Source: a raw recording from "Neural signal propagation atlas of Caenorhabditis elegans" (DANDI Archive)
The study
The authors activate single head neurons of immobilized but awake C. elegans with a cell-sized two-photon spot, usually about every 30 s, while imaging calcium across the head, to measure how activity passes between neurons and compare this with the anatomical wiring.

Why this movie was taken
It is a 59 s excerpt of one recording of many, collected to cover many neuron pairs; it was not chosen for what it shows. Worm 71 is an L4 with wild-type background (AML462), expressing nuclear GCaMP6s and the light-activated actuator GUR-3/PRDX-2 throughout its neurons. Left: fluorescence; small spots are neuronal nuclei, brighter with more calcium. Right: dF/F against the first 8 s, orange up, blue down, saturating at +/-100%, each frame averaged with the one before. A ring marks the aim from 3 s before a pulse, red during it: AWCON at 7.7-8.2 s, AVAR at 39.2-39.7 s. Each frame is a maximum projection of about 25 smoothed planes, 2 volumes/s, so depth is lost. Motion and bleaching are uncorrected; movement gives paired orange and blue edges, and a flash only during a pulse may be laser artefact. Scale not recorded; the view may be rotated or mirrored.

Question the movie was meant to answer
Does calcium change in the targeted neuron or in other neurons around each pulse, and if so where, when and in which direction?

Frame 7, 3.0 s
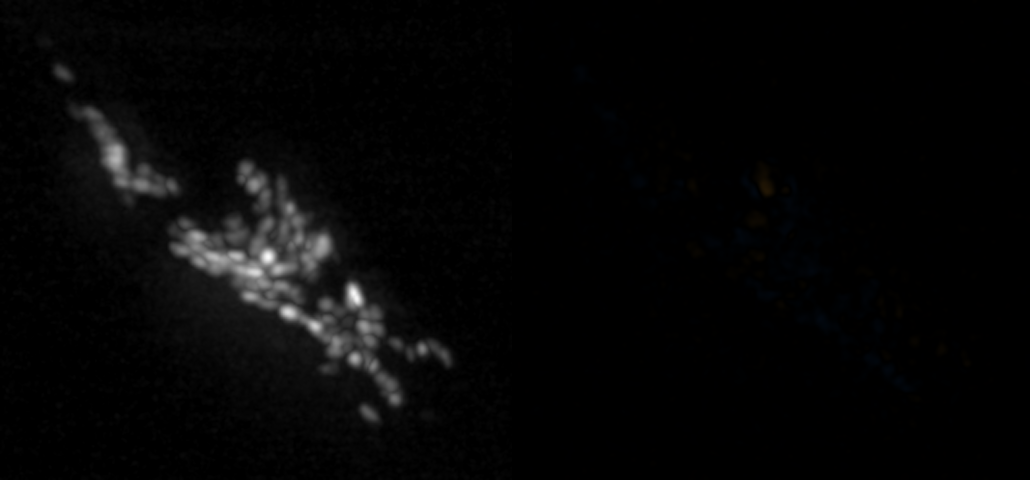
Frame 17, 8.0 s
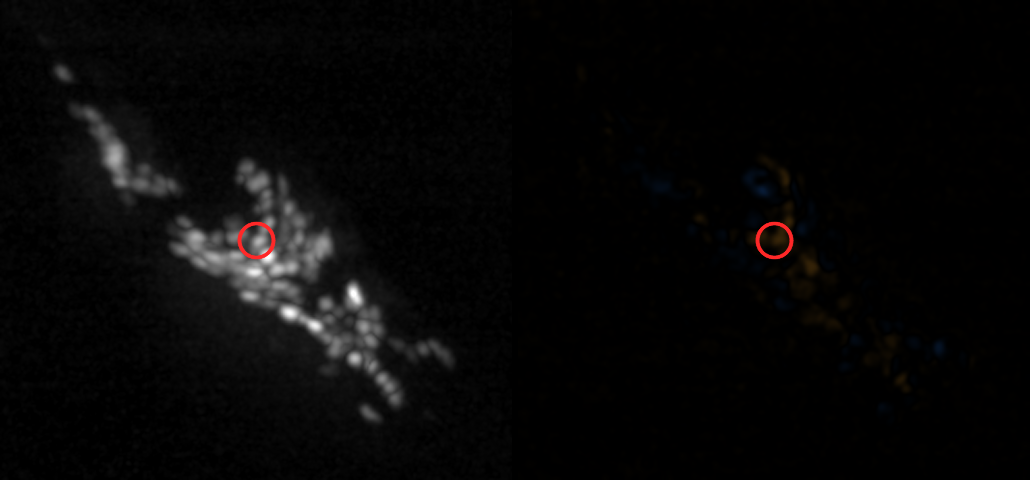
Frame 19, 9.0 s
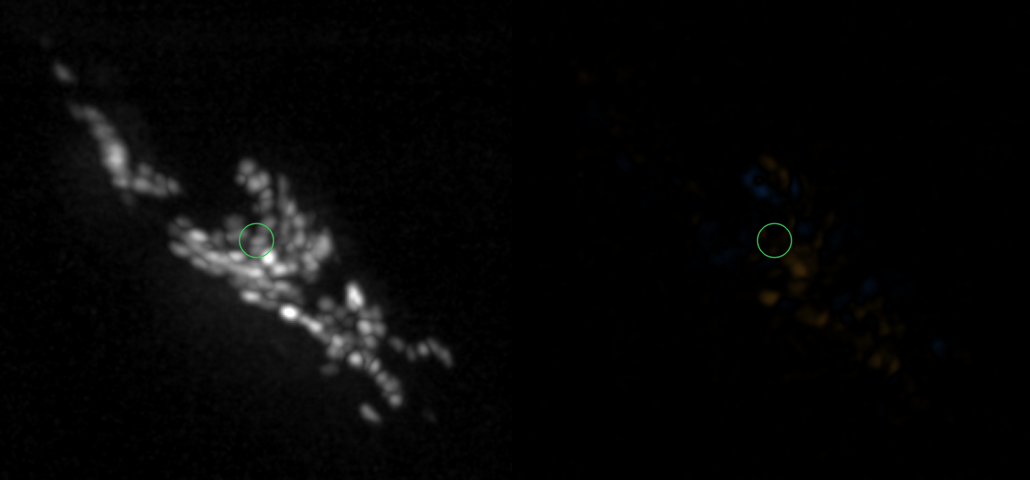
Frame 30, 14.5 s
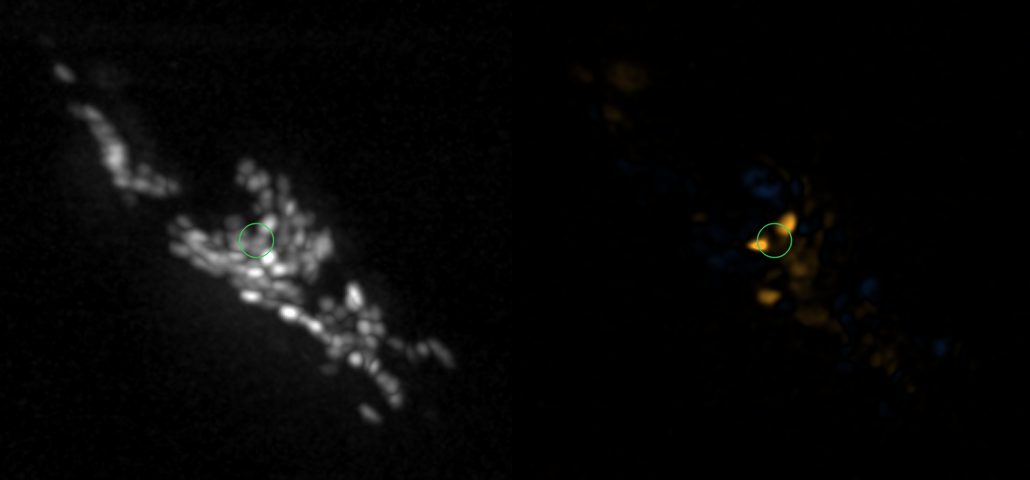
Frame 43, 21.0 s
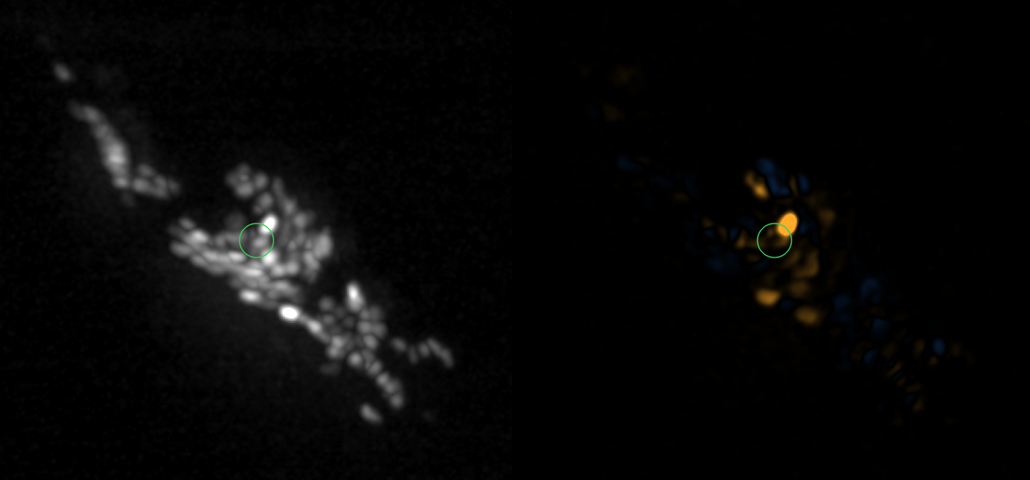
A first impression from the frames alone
Apparent hand-off: a transient in one cell peaks as its neighbour ignites. Seen: the cell toward the small chain rises from about 9.5 s, peaks near 14 s and mostly decays by 19-21 s. The second cell starts near 13 s and is at full strength by 16 s. Inferred: the first could be AWCON with the aim slightly off, and the second a partner that converts a brief input into a lasting state. The order would also fit inhibition of the first cell by the second, ordinary decay, or unrelated events. The first site looks narrow and pointed rather than round, and tissue moves beside it at 11-11.5 s, so overlapping nuclei in the projection are possible.

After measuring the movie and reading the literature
Brief cell transient, then a lasting neighbour rise
In one trial, a laser pulse aimed at one worm sensory neuron was followed by a brief rise in a nearby nucleus and then a lasting rise in another, a pair not seen after the eight other pulses tested, so we cannot say that the first cell switched on the second.

The test this claim most needs, repeat AWCON trials with cell identity and depth, could not be run: none of the five other movies aims at AWCON. What follows concerns one trial.

Two nuclei beside the AWCON aim brightened in turn. The first (A) leaves baseline 1.8 s after the pulse starts, has a broad maximum near 14 s at about +230-260%, and decays with a time constant near 3.7 s. The second (B) rises from about 12.5-13.5 s, before A's maximum, and holds about +230% to 39 s. They are separate and stationary, and frame-to-frame jitter does not explain them. The observation is confirmed.

Is it a hand-off? Using one set of criteria on nine marked pulses in six worms, the pair occurs near one, this one; the early transient near two; the late lasting rise near six, compared with 10% of distant discs. The criteria were shaped by this trial, so only the other eight pulses are a test, and none shows the pair. Late lasting rises near an aim are therefore common and usually come without a detected early transient, so B does not need A.

Was A the struck cell? Its time course almost overlays the ADLR response in worm 70, which suggests a pulse-evoked transient. But the brightest excess in the pulse frames is at the ring centre, 0.8 raw pixels from it, while A shows almost none, and none after jitter correction. Across nine pulses such maxima lie within 0.8-6.0 raw pixels of the ring. Here the flash is partly confounded by jitter, since the same nucleus reaches similar values in later jitter frames. On balance A may be a neighbour or a downstream cell, and AWCON may be the nearly silent nucleus in the ring.

An integral of A fits B (R2 0.93-0.94), but a sigmoid with no A input fits as well (0.953). Another site was ramping before the pulse, so background activity was under way.

Could the processing produce it? The maximum projection can merge or hide nuclei at different depths, so A and B cannot be assigned to cells. Two-frame averaging affects only the right panel; the timings are from the left. The excerpt gives only 7.7 s before the pulse, too short to measure how often A or B fires alone.

The source paper covers this class of event, not, in the text found, this pair. AWC exciting AIB and sustained AIB calcium are known; whether B is AIB is unknown. What is left as new is one unnamed pair in one trial. Observation confirmed, hand-off unproven.

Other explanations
1. B recruited by the pulse independently of A (direct, weak or polysynaptic): about 40%. For: 5 of 6 late lasting rises near aims had no A-like transient. Against: B begins about 5 s after the pulse; according to the paper most close neighbours do not respond.
2. B spontaneous or a network state change: about 40-45%. For: site C was ramping before the pulse; after the AVAR pulse 29% of distant discs held a B-like rise. Against: only 1% did after this pulse, and B was stable before.
3. A struck by a misplaced laser: part of the 40% above; the flash position is against it.
4. B inhibited A: under 5%. The ADLR transient decays alike with no B-like rise near it.
5. One displaced nucleus: under 3%; both are lit at once and still.
6. Motion or focus artefact: under 5%; jitter explains about 20% of A's fast variance and B survives its removal.
7. B as integral of A: R2 0.93-0.94, but a sigmoid without A gives 0.953, so the shape does not discriminate.

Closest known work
Nearest, PMC10632145 (opened, passages): same dataset; pulse, autoresponse, later downstream responses of variable shape. Differs: pooled trials with named cells. Left as new: only this single unnamed pair and its order, in 1 trial.
PMC7644224 (opened, passages): states that AWC activity inhibits AIY and AIA and activates AIB, citing earlier work. Differs: B has no identity here.
PMC6193023 (opened, passages): strong quinine gives large, sustained AIB calcium through GLR-5. Differs: ASH input, chemical stimulus.
PMC5142811 (opened, passages): with noxious heat AWC-OFF rises and AWC-ON falls. A rises; A's identity is unproven.
PMC11228852 (opened, passages): strain and actuator background.
PMC6894930 (abstract only): AIA reliability depends on combined sensory inputs.

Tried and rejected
Against my first reading: I had put A as very probably the struck AWCON; the flash test lowered this. I had counted an early-then-late order in worm 35; under uniform criteria it has no A-like transient, so it is withdrawn, and worm 26 I1R also fails the criteria. Jitter as the cause of A or B: rejected. Displaced single nucleus: rejected. Kernel test: uninformative. A first null search missed A and was discarded; the second finds A, B and a site with a larger rise (1.84 v B 1.60) in the moving upper cluster. The worm 66 transient trace is movement. The criteria in a check were set after seeing A and B, so finding them here is by construction; the other 8 pulses and the distant discs are the test. A first trace script failed. Searches for Gordus et al. 2015 did not return it.

